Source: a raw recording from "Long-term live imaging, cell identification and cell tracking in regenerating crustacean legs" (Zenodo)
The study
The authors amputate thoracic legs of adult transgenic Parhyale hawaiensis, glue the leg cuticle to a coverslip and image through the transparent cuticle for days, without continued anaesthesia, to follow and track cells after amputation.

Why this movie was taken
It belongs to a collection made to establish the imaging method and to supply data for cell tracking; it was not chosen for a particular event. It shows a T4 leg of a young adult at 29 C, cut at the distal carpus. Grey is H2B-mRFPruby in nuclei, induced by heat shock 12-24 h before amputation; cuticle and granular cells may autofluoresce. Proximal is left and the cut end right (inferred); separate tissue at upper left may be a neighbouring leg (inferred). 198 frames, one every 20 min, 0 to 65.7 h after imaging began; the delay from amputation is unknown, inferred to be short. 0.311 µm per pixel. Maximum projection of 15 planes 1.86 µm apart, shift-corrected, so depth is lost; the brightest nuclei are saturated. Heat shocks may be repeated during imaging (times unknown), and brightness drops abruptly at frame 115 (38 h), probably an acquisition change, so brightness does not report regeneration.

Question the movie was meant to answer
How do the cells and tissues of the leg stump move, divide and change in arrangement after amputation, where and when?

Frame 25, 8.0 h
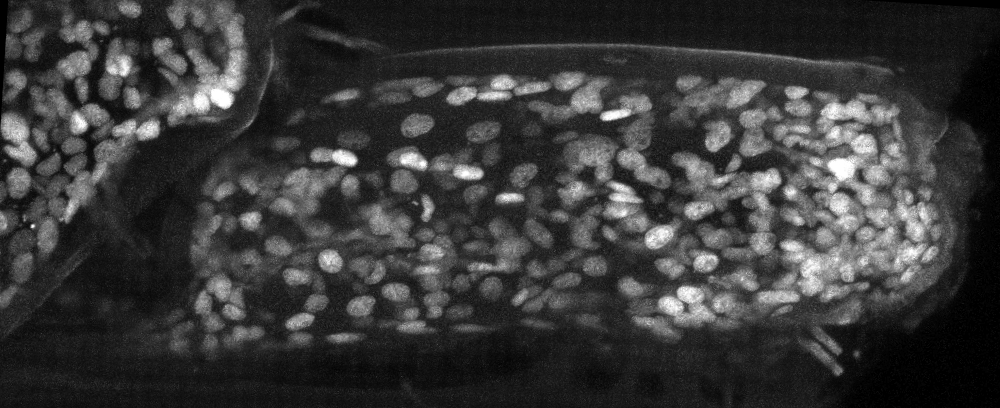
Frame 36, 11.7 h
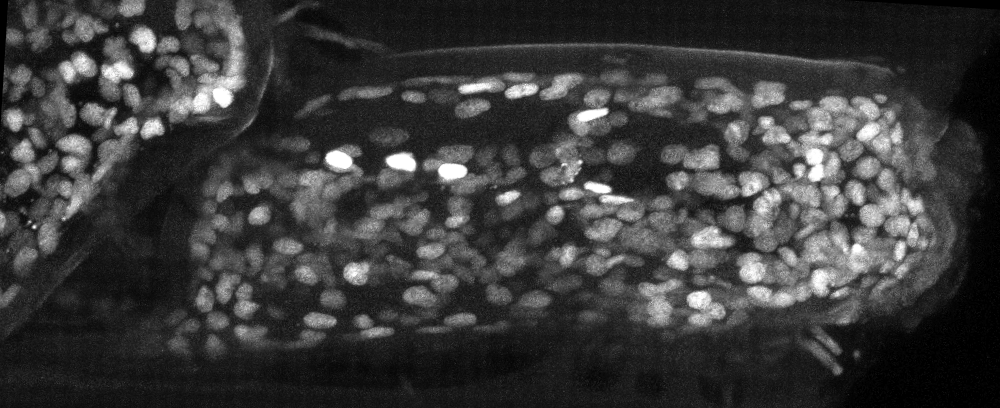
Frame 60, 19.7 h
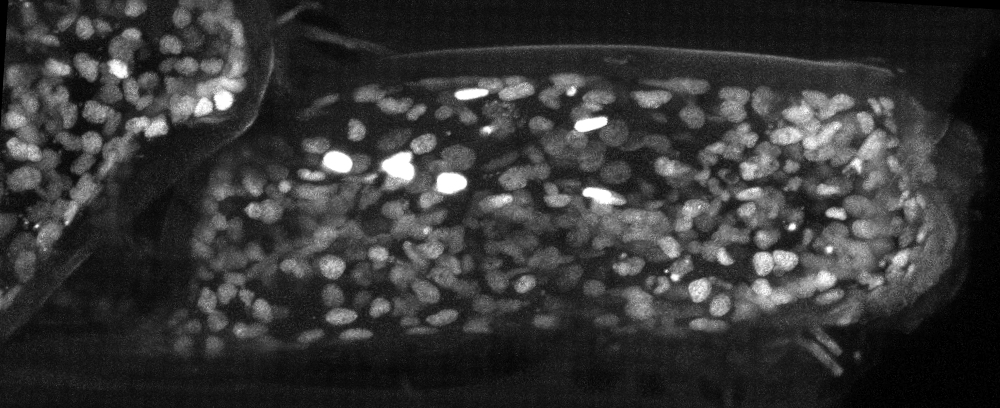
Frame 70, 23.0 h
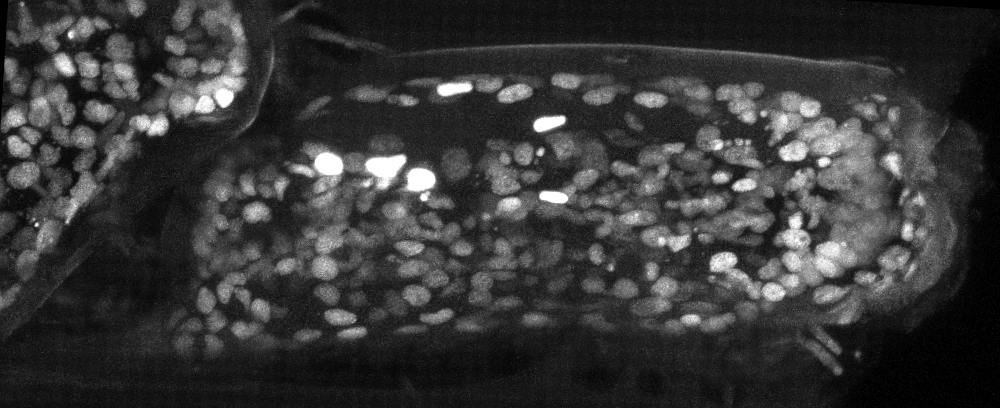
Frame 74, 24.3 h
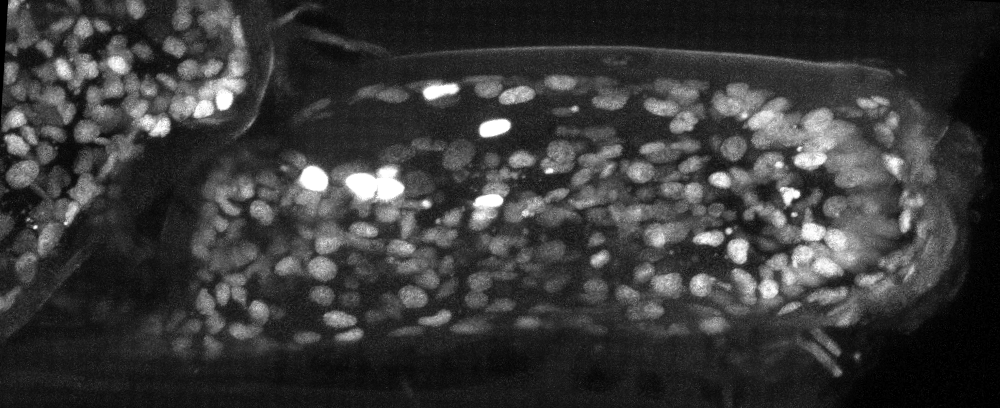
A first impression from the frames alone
A few internal cells become far brighter in H2B-mRFPruby than their neighbours hours after imaging starts. Seen: these nuclei are not exceptional at 0-5.3 h, stand out by 8.0 h and are saturated by about 9.3 h, while nearby epidermal nuclei change little. Several stay among the brightest to 65.7 h. The same set recoils together at 20-26 h, so they probably share a tissue such as muscle, tendon or nerve sheath. Inference: the reporter is driven by heat shock, so damaged or overloaded cells may have activated the promoter through their own stress response. Other explanations are stronger response of one cell type to a repeated heat shock, polyploidy, or low H2B turnover in non-dividing cells. A global intensity change cannot explain so selective a rise.

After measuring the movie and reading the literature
Three leg-stump nuclei brighten far above neighbours
In one freshly cut crustacean leg, three inner nuclei gained at least two to three times their heat-shock-driven red label within hours while most tracked nuclei gained about a fifth to a third; what set this off, and which cells they are, cannot be told from the movie.

The label is a histone made under a heat-shock promoter, so brightness reflects how much label a cell made and kept. The decisive tests of cause are missing: no heat-shock log, no uncut leg, no unclipped stack and no cell-type marker.

What is seen is that three flat nuclei in the inner carpus turn from ordinary grey to saturated between about 4 and 9 h, from background-subtracted values of 60-80 to over 230. Among automatically tracked stump nuclei, two distinct ones of about 28 more than double over frames 10-30, with a median gain of 1.33; the third doubles in its seeded track. None of 11 upper-left nuclei, 12 distal nuclei or 56 nuclei in a quiet window does so. A maximum projection does not sum overlapping nuclei, but it hides depth and could let a bright nucleus replace a dim one. Three smooth, simultaneous and lasting rises make that unlikely, though raw depth was not checked. Clipping hides the true gain and everything later.

The rest of the description is weaker. A flat nucleus near the haemolymph space and one of the mid-distal pair are already bright in the first 2-3 h, and the upper-margin nucleus saturates late. Retraction is shared by dim neighbours, so it identifies no tissue. Nor are the neighbours static: upper-left tissue and distal stump brighten too, perhaps a fifth of it optical.

The second movie, li48-t5, repeats an early general rise but not the selective one: 34 of 82 tracked nuclei more than double. Later it dims for about 2 h and then brightens, as expected of the stage heat shocks in the Methods.

My preferred inference, at about 0.55, is that a general boost of label is taken up unequally, most by a few inner cells in li51. Evidence against it is substantial. No clear dip precedes the first rise, the shock before amputation seems too early, and li48's early rise is stronger and broader than its probable heat-shock rise (median 1.85 against 1.30). A response to cutting or handling therefore stays open at about 0.25 (selective or general). It is not favoured, because the three cells lie far from the cut and survive, li51 has no gradient towards the wound, and li48's gradient is not monotonic and rests on few tracks.

The nearest paper opened is the source itself, which notes large intensity variation and repeated heat shocks; a mouse study shows cell types differing in heat response. What remains new is a count and timing in three nuclei of one leg. Their identity, the trigger and the mechanism are untested.

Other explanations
R1. Cut, handling or other stress activates the promoter, alone or selectively: about 0.25. For: early timing in both movies; points (a)-(c); in li48 the early gain rises from 1.34 (x<150, n=30) to 2.07 (x 450-600, n=9), while the 41-50 h rise is 1.46 to 0.94 over the same bins (n=15 and 2). Against: the most distal li48 bin is 1.04 (n=3), so the gradient is not monotonic; li51 shows none (upper-left 1.26, proximal stump 1.20, distal 1.03); A-C are far from the cut and do not fragment.
R2. Focus, depth shift or overlap: about 0.06. A maximum projection does not add signals, so overlap alone cannot exceed the brightest nucleus; but a brighter nucleus moving into the 28 um stack, or over a dim one, could mimic a rise. Smooth simultaneous change in three separate nuclei, lasting to the end, argues against it. Not tested in raw z.
R3. Gain or optics alone: about 0.02 for the selective part; perhaps 20% of the general rise.
R4. Gene dosage, polyploidy or slow turnover as the main reason: about 0.1, untested. Slow turnover fits persistence, but not the rise by itself.
R5. Dying, condensing nuclei: about 0.02; no fragmentation or progressive shrinkage (area measures are noisy).

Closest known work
Nearest: PMC12334163 (source; opened in passages): same legs, reporter and repeated shocks, and uneven intensity noted. Left as new: timing and counting a selective rise in three nuclei of one leg, and a broad early rise in the other.
PMC8741210 (opened in passages): same construct, said to express in all cells after heat shock; shocks 24 h before and 65 and 138 h after amputation. No selective cells in the passages read.
PMC5079749 (opened in passages): PhHS reporters in cut legs; proximal muscle persists, distal muscle degenerates. No selective brightening in the passages read.
PMC7247426 (opened in passages): mouse utricle cell types differ in HSP induction by the same heat; same principle, different animal and native genes.
PMC3633856 (opened in passages): Hsp70 increases after mouse muscle injury; makes R1 plausible only.
PMC10085756 (opened in passages): Drosophila heat-shock promoters leak below heat-shock temperature; integration site and tissue can matter. Not a wound study.

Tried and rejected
Image-border widths as a record of stage shift: pixel noise only. Cuticle registration: about 2 px at most, no heat-shock jump. Flat-pair tracks merged, an extra seed (G) merged with F, and later A-C tracks converged; those parts were not used for ratios. Automatic tracks counted B twice, corrected above. Half-maximum area is merge-prone. My earlier statement that li48 has an equally wide spread was wrong: its spread is wider and its rise broad. In li51, gain does not depend on starting brightness (rho -0.08, p 0.63). Searches found no paper on selective PhHS expression.

